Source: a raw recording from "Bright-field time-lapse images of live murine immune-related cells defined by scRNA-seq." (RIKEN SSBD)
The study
Single live mouse cells were filmed in bright field (Nikon Ti2-E, 20x objective), then isolated by an automated cell picker and profiled by single-cell RNA sequencing, which gave each cell its type. One set covers three cell lines (T cell, leukemia, hematopoietic progenitor); the other covers primary peripheral blood mononuclear cells (CD4+ T, CD8+ T and B cells).

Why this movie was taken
It is one of many single-cell recordings collected to pair label-free images with a sequencing-defined type; it was not chosen for any event. It shows one primary mouse CD4+ T cell. There is no fluorescent marker: grey levels are optical contrast and depend on focus. 30 frames, 1 min apart, 0 to 29 min; field 32 x 32 µm, one focal plane. Frames were enlarged 4x (0.08 µm per pixel as shown; original 0.32 µm) with one fixed linear contrast; none were dropped or averaged. The crop appears to be re-centred on the cell in each frame (inferred), so travel across the dish cannot be read. No treatment, stimulus or control is recorded; medium, temperature and substrate are unknown. Genotype is not given.

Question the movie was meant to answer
What do the shape, outline and internal texture of this live CD4+ T cell look like over 29 min, and do they change?

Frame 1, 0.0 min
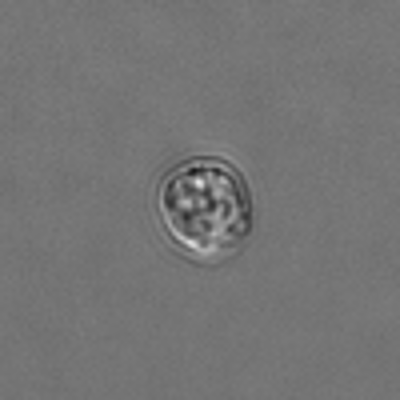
A CD4+ T cell drawn from blood is a small lymphocyte: in resting cells generally, a nucleus packed with condensed chromatin fills most of the volume, leaving a thin rim of cytoplasm for mitochondria, a centrosome and a few vesicles. A cortex of actin and myosin lies under a microvillus-covered membrane and sets the shape. Stiff, evenly tensed cortex keeps the cell round; in other work, chemokine or antigen-receptor signals polarise it into a leading edge and a trailing uropod, or make it spread. Here no stimulus is recorded, so the film asks what this cell's cortex and contents do on their own over half an hour, before sequencing defines its identity.

The cell is now compact and nearly round, about 7 by 8 µm, a size that fits a resting cell better than an enlarged blast. Its margin is continuous, with no lamellipodium, uropod or detached fragments, so it looks intact and unspread. One flank is slightly fuller and holds a small rounded feature at the edge, possibly a shallow bulge of cytoplasm or a vesicle. The coarse interior mottling probably combines chromatin clumps with overlying organelles; without a label, and with contrast dependent on focus, I cannot separate them or trace the nuclear envelope.

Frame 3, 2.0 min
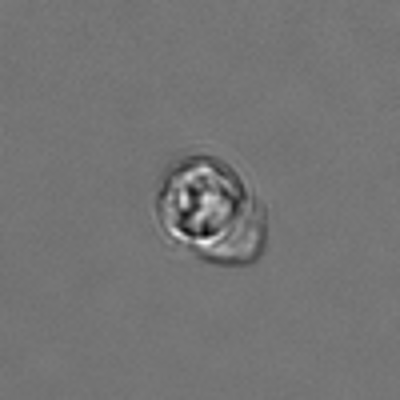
The CD4+ T cell has broken its symmetry, pushing a broad, clear lobe out from the flank that was already slightly fuller, so that fullness was probably the start of this protrusion. Most of the extension came in the first minute. By 2 min the lobe, about 3 µm long, is blunter and squarer and has shifted along the flank, while the rest of the cell is rounder. The lobe lacks the coarse texture of the body, so it is probably cytoplasm with few large organelles, the nucleus staying behind.

Against the faint texture of the background, the cell has also travelled about 18 µm in two minutes, with the lobe on its leading side. It may be crawling, or fluid may be carrying a loosely attached cell: smooth, round B cells in other recordings of this dataset are displaced as fast without any protrusion.

Arp2/3-driven actin assembly could push out a pseudopod, or cortical myosin could squeeze out a bleb where cortex is weak. Blebs inflate within tens of seconds (PMC9337749) but were not seen in control cytotoxic T cells (PMC7028084); the cornered, reshaping edge also leans toward actin, weakly. The interior pattern has changed, through rotation, deformation or a focus shift.

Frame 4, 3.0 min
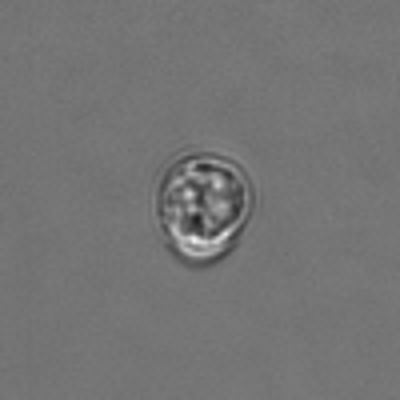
The CD4+ T cell no longer carries its 3 µm lobe, which within a minute has become a smooth, shallow cap, roughly 1 µm deep, centred farther around the margin. The body beside it is slightly fuller and the former shoulder has rounded off. Against the background, the body has moved about 5 µm, roughly the way the lobe pointed, and now covers the ground the lobe occupied, while the leading margin lies about 3 µm farther on. The lobe's end was therefore not pulled back across the dish. The body could have flowed forward into it, with myosin contraction behind. Alternatively, if fluid is carrying the whole cell, the lobe could have been drawn back into a body that was moving anyway.

A life of about two minutes weakens my earlier lean toward an actin pseudopod, since blebs are also short-lived, though unanchored pseudopods are too. The sideways shift could be protrusive activity travelling around the cortex, but a loosely attached cell rolling would also carry the lobe around and foreshorten it. The rearranged interior fits rolling, but a focus change could contribute.

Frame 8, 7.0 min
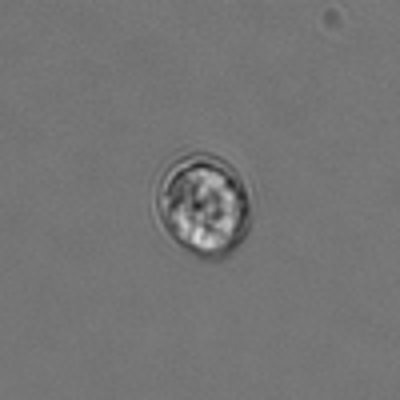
The CD4+ T cell repeats its protrusion on neighbouring parts of the same flank and continues to travel in steps. A cap at 4 min merges with a fuller body by 5 min; by 6 min a clear lobe about 3 µm long projects behind a slight waist, and by 7 min only a thin rim is left beside an oval body.

A small particle stays fixed relative to the background from 4 to 8 min, so it is a sound reference. Against it, the cell moves less than 1 µm as the lobe grows from 5 to 6 min, then shifts roughly 4 µm toward the lobe in the next minute, while the lobe's front does not draw back. The lobe probably vanishes because the body, nucleus included, moves into it. A pause during protrusion followed by a step into the lobe fits amoeboid movement, perhaps with rear myosin contraction driving contents forward. It does not establish crawling: fluid carrying the cell in the direction it was already going could give the same step, and rounded B cells in this dataset move that way. Actin pushing and blebbing both remain possible at the front.

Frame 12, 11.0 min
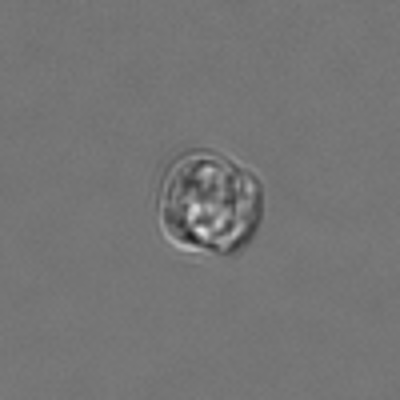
The CD4+ T cell keeps its front active for three minutes, then divides protrusion between two flanks while the whole cell makes a larger step. A crescent at 8 min broadens into a cap by 9 min and by 10 min projects about 2 µm beyond the body, its edge notched and uneven. Over those minutes the cell advances only 1 to 2 µm per minute, with the lobe leading. In the next minute it moves about 5 µm, so the body passes over the ground the lobe occupied. The cell is now wider, with a roughly 2 µm-thick lobe ending in a corner on one side and a smoother, shallower bulge on the other.

The notched edge favours local actin assembly over a simple bleb, which pressure would round. The notch may mark a front splitting, with the halves becoming the two flank lobes, as in pseudopod splitting in other amoeboid cells; one-minute sampling also allows collapse followed by fresh protrusions. The curved boundary behind the lobe probably marks the nucleus and crowded organelles, held back from the front. The step might be the body following its lobe or a loosely held cell being carried.

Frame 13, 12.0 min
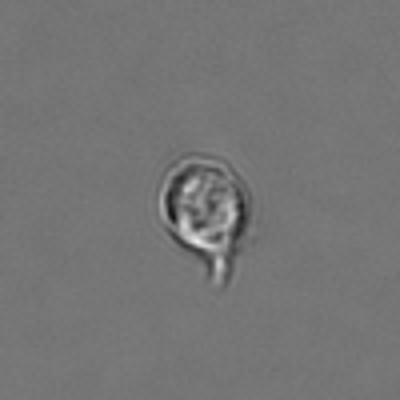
The CD4+ T cell has drawn in both flank lobes and now carries a narrow stalk, about 3 µm long and 1 to 2 µm wide, rooted close to where the larger lobe ended in a corner. The body is again compact, roughly 7 by 7.5 µm, tapering toward the stalk. The coarse contents, probably including the nucleus, stay in the body.

The shape resembles a uropod or a tail held at its tip, but its position argues against that. Against the background the body has moved by only about 1 µm since 11 min, and the stalk reaches about 3 µm beyond the former outline, roughly along the cell's course. It was therefore pushed out onto new ground, not left behind as the body pulled away. Actin assembly probably extended it as a slender probe from the corner of the lobe; pressure-driven cytoplasm in a narrow protrusion is possible. The stalk's tip fades, perhaps by leaving the focal plane, so its true length and any attachment are unknown. The body's smaller outline could mean that it became taller, and does not show volume loss.

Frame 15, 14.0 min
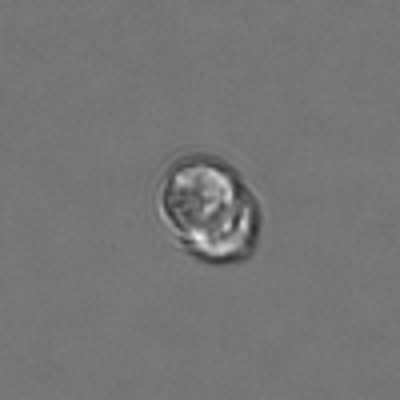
The CD4+ T cell advances over its stalk within a minute, then sends a new broad lobe out from the same side. From 12 to 13 min the cell moves 3 to 3.5 µm toward the stalk, and its margin now lies about where the tip was. At 13 min it is compact, about 7 to 8 µm across, with one blunt corner near the old stalk base. By 14 min a crescent about 2 µm thick wraps that flank, lengthening the cell to roughly 9 to 10 µm, while the cell moves another 2 µm.

The stalk was probably filled or overrun by the advancing body; contraction could also have drawn it in while the cell was being carried forward. No fragment is visible, but it could have tilted out of focus. The renewed protrusion on this leading side agrees with a forward probe, not a uropod.

The angular rim again suits actin-driven spreading better than a simple bleb. A sharper curved boundary, probably around the nucleus and crowded organelles, separates the body from the lobe. Bands inside the lobe could be membrane folds, organelles or focus fringes.

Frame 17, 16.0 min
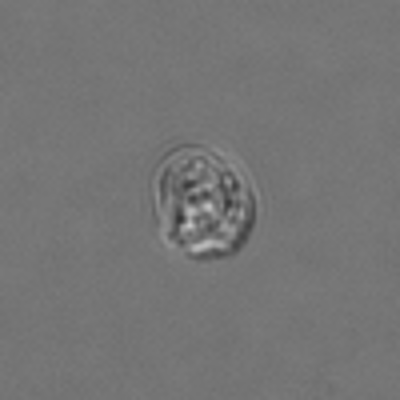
The CD4+ T cell no longer keeps a compact body apart from a clear lobe: its contents now extend through most of an oval about 8 by 9 µm. By 15 min the curved boundary behind the lobe is gone, and coarse material reaches close to the leading margin, which carries a small pointed tip. By 16 min that tip has given way to a blunt, nearly straight edge with a notch at one corner.

Against the background the cell travels nearly 12 µm in these two minutes, first toward the lobe and then onward, and by 15 min its trailing margin overlaps the ground the lobe had occupied. The body and nucleus probably moved into the lobe, but because the whole cell went much farther than the lobe's depth, cytoplasm could have flowed back while fluid carried the cell. The cornered edge suggests that local actin remodelling continues there.

Many small dark and light spots, probably organelles or vesicles, now stand out inside a paler margin. The cell may have flattened, but its outline is no larger than before and a focus shift would also weaken the rim and expose detail, so I do not read this as stable spreading or new granules.

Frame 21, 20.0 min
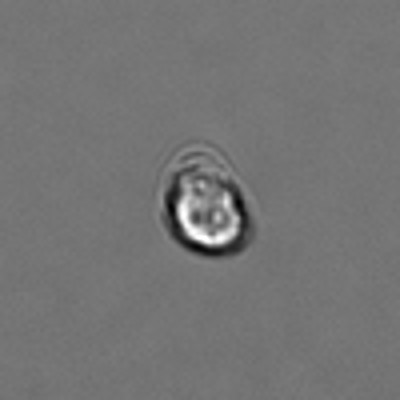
The CD4+ T cell keeps travelling on its course, but its thin lobe is now at the trailing end and, briefly, a stalk reaches out ahead. By 17 min the pale margin of the previous frame has become a crescent about 2 µm thick beside a rounded body, so that margin was probably real thin cytoplasm, not only a focus effect. The crescent lies on ground the cell already covered, while the dense body has moved ahead, so it looks left behind, not newly pushed out. A nub appears at the leading end at 18 min. By 19 min the cell is 12 to 13 µm long, with a stalk of 3 to 4 µm extending beyond its former front; a minute later the body covers the stalk's ground and a 2 µm cap remains behind.

A faint particle stays fixed on the background while the cell nears it by about 8 µm from 16 to 18 min. The stalk reaches close to it, so the stalk was probably a forward probe, not a uropod. The cell goes the same way, at 3 to 4 µm per minute, whether its lobe leads or trails. This favours some passive transport over crawling by the lobe alone. The stronger rim at 20 min may mean a taller, rounder body or refocusing.

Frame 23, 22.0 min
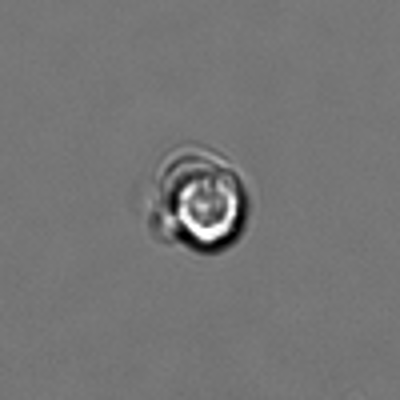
The CD4+ T cell slows almost to a stop and rounds up, keeping a thin lobe on its trailing side. It moves about 3 µm to 21 min and only about 1 µm in the next minute, settling over the spot where the faint particle had been. It may have caught on the particle or gained hold of the surface; the coincidence does not prove either. The body goes from a broad oval at 20 min to nearly circular at 21 min, about 7 µm across, then to roughly 6 by 6.5 µm with a thicker, stronger rim. Cortical myosin tension is probably pulling it into a taller, rounder shape; a focus shift could add to this, so I do not infer lost volume.

The lobe narrows to about 1.5 µm at 21 min, then reappears as a 2 µm crescent shifted along the flank. A lobe has been present in each frame since 17 min, but on the side the cell was leaving, so membrane and cytoplasm lagging behind the body fit at least as well as a front renewed by actin.

A blurred knob, 2 to 3 µm wide, appears beside one end of the crescent at 22 min, inside the outline the cell had a minute earlier. It is therefore probably a piece of margin left behind as the body shifted, though a second protrusion or a touching particle is possible; its continuity with the cell is not resolved.

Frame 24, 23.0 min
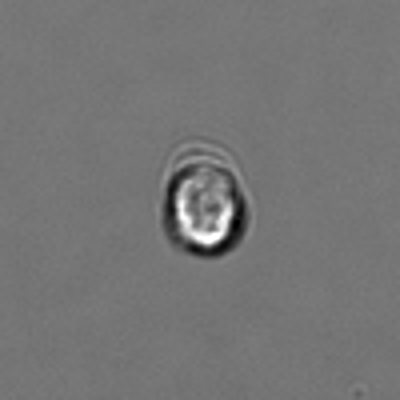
The CD4+ T cell brings its body and thin lobe into line, forming one long axis, while staying almost in place. The nearly round body lengthens within a minute to about 7 by 7.5 to 8 µm, and the lobe, now a smooth cap about 1.5 µm deep, sits over one end of the long axis. The cap's outer edge hardly moves, and the lengthening comes mainly from the opposite end, which extends by about 1 µm. The cell is therefore probably relaxing cortical tension and letting its contents shift away from the cap, not pressing forward into it. The rounding I linked to myosin was brief. The cap could be held membrane or a quiet front kept up by actin assembly; its smooth outline does not decide.

The blurred knob is gone, leaving a softer, slightly fuller margin on that flank. This favours a piece of the cell drawn back in, and its cytoplasm could account for some of the body's enlargement. A particle that detached and left focus remains possible. The cell as a whole shifts by only about 1 µm, so it is not advancing under the cap.

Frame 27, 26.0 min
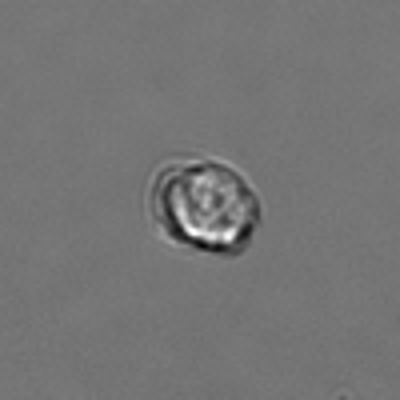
The CD4+ T cell breaks its brief axis and rebuilds it in another direction, shifting back and forth by 1 to 2 µm without net travel. By 24 min the cap is absorbed into a nearly round body, about 7 µm across, while a stalk roughly 3 µm long trails from the opposite side. The body has moved 1 to 2 µm into the cap, whose outer edge stayed put, and the stalk ends close to where the margin lay a minute before. So this stalk, unlike the earlier ones, was probably left behind as the body withdrew, as a held tether or contracting uropod would be. Its blurred tip is probably out of the focal plane.

By 25 min the stalk is gone while the body has barely moved, leaving a slightly thicker margin near its root, so cytoplasm was probably drawn back in by myosin contraction. At 26 min the body shifts about 2 µm sideways and a thin lobe, about 1.5 µm deep, appears on the side it is leaving, within the ground it covered before. The lobe may thus be margin lagging behind, not new actin-driven protrusion; the opposite, advancing margin becomes angular. Coarse contents now reach that margin, suggesting that the body has relaxed or flattened; refocusing may also contribute.

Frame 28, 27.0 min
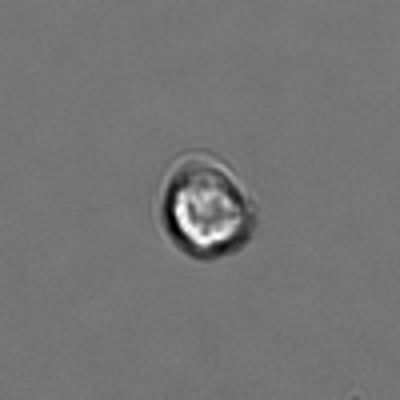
The CD4+ T cell moves its body back into the thin lobe seen at 26 min, and a new cap shows about a quarter turn around the margin. The earlier lobe is gone, and a smooth, thin cap about 1.5 µm deep now covers an adjacent flank. A small particle just inside the field has kept its place on the background since 23 min and gives a reference: against it, the old lobe's outer edge barely moves, while the body behind it and the opposite margin shift 1 to 1.5 µm toward it. The lobe was therefore filled, not withdrawn, as in the 5 to 7 min cycle. The new cap's outer edge has hardly advanced either, so the cap may be thin margin exposed as the dense contents moved, and need not be a new actin front.

The body is rounder, about 7 µm across, with a thicker rim, so the relaxation suggested at 26 min was brief: cortical tension has probably risen again, or focus has shifted. The angular margin has shrunk to a faint nub, perhaps a remnant of that edge. The cell is shuffling its contents within nearly the same footprint; rolling could also move the cap.

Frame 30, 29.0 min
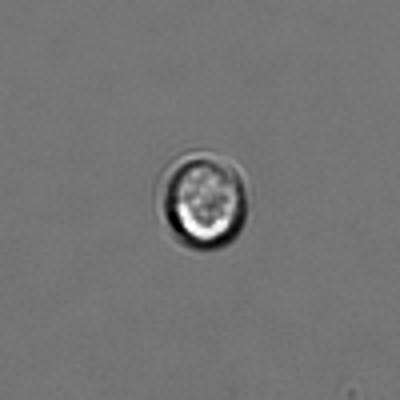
The CD4+ T cell ends the film compact and nearly smooth, with neither cap nor flank nub by 28 min. It is then an almost round cell about 7 µm across, with coarse texture nearly filling the outline. By 29 min it narrows to an oval roughly 6 by 7.5 µm with a stronger rim, probably from renewed cortical tension, though refocusing could contribute. A shallow shoulder, under 1 µm deep, beside one end could be a new protrusion starting or a membrane fold.

Against the reference particle, which stays fixed, the cell shifts about 1 µm and mostly returns. The cap's outer edge moves by no more than about half a micrometre as the cap vanishes, so dense contents probably spread back under it.

Over 29 min the cell remains intact and cycles between rounding and transient polarity, without stable spreading or a lasting front. It travels about 74 µm in the first 21 min, then stays within about 2 µm of one spot while its shape keeps changing. Its cortex is clearly active, but the travel is not proof of crawling, because featureless round B cells in this dataset are displaced as far or farther.

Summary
A CD4+ T cell sets its shape by balancing actin assembly, which pushes thin lobes outward, against cortical myosin tension, which rounds the body. Neither is labelled here, so their roles are inferred. The cell starts compact (0 min, about 7 by 8 µm), then pushes out a clear lobe by 2 min that is gone by 3 min. From 5 to 7 min a new lobe forms and the body probably moves into it. Lobes then appear on two flanks (11 min), and a narrow stalk extends forward (12 min) and is overrun (13 min). At 14 to 16 min another lobe gives way to a cell filled with coarse contents. From 17 min a thin lobe trails; at 19 min a stalk also reaches ahead, giving a cell 12 to 13 µm long. A cap remains through 23 min, a trailing stalk appears at 24 min, and thin lobes show at 26 and 27 min. The cell ends as a compact oval (29 min). Against the background and three fixed particles, it travels about 74 µm on a fairly straight course in 21 min, slowing from about 9 to about 3 µm per minute, then stops. It stays intact, without stable spreading, a lasting front or division.

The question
The movie answers this partly. It clearly shows that the cell's shape and outline change: the cell alternates between a compact, 6 to 8 µm body (0, 7, 13, 25, 29 min) and forms with a thin lobe (2, 6, 14, 23 min), a stalk (12, 24 min) or both (19 min). Internal texture also looks different: coarse mottling at 0 min, many small spots at 16 min, and a strong rim around softer mottling at 23 and 29 min. Those differences cannot be assigned to chromatin or organelles, because cell height, rotation and focus also alter them. One focal plane, no label and one cell leave texture unresolved.

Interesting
1. The cell travels about 74 µm, yet may not be crawling. Its lobe leads for much of the first 14 min and trails from 17 min without a change of course, and two smooth, round B cells in the same dataset are displaced roughly 190 to 240 µm in the same general direction. Fluid flow over a weak attachment could explain much of the travel; protrusions might add to it. I am confident of the displacement and unsure of its cause. Inert beads beside the cells, ICAM-1-coated and inert surfaces, and actin inhibitors would separate drift from motility.

2. The travel stops at 21 to 22 min over the spot where a fixed particle had been, soon after a stalk reached close to it. The cell may have caught on the particle or attached to the surface; coincidence is possible and confidence is low. Interference-reflection imaging during the approach would show whether contact forms.

3. Several lobes and stalks have different origins. The stalks at 12 and 19 min extend onto new ground, whereas the stalk at 24 min and the lobe at 26 min lie on ground the cell had covered, as if left behind by the shifting body. Confidence is moderate, given one-minute sampling. LifeAct, a nuclear dye and imaging every few seconds would separate pushing, blebbing and lagging membrane.

4. The rim is strong from 20 min, about when the cell stops, compared with 0 and 7 min. The cell may have become taller and rounder; focus drift is equally plausible. Z-stacks with focus lock would decide.

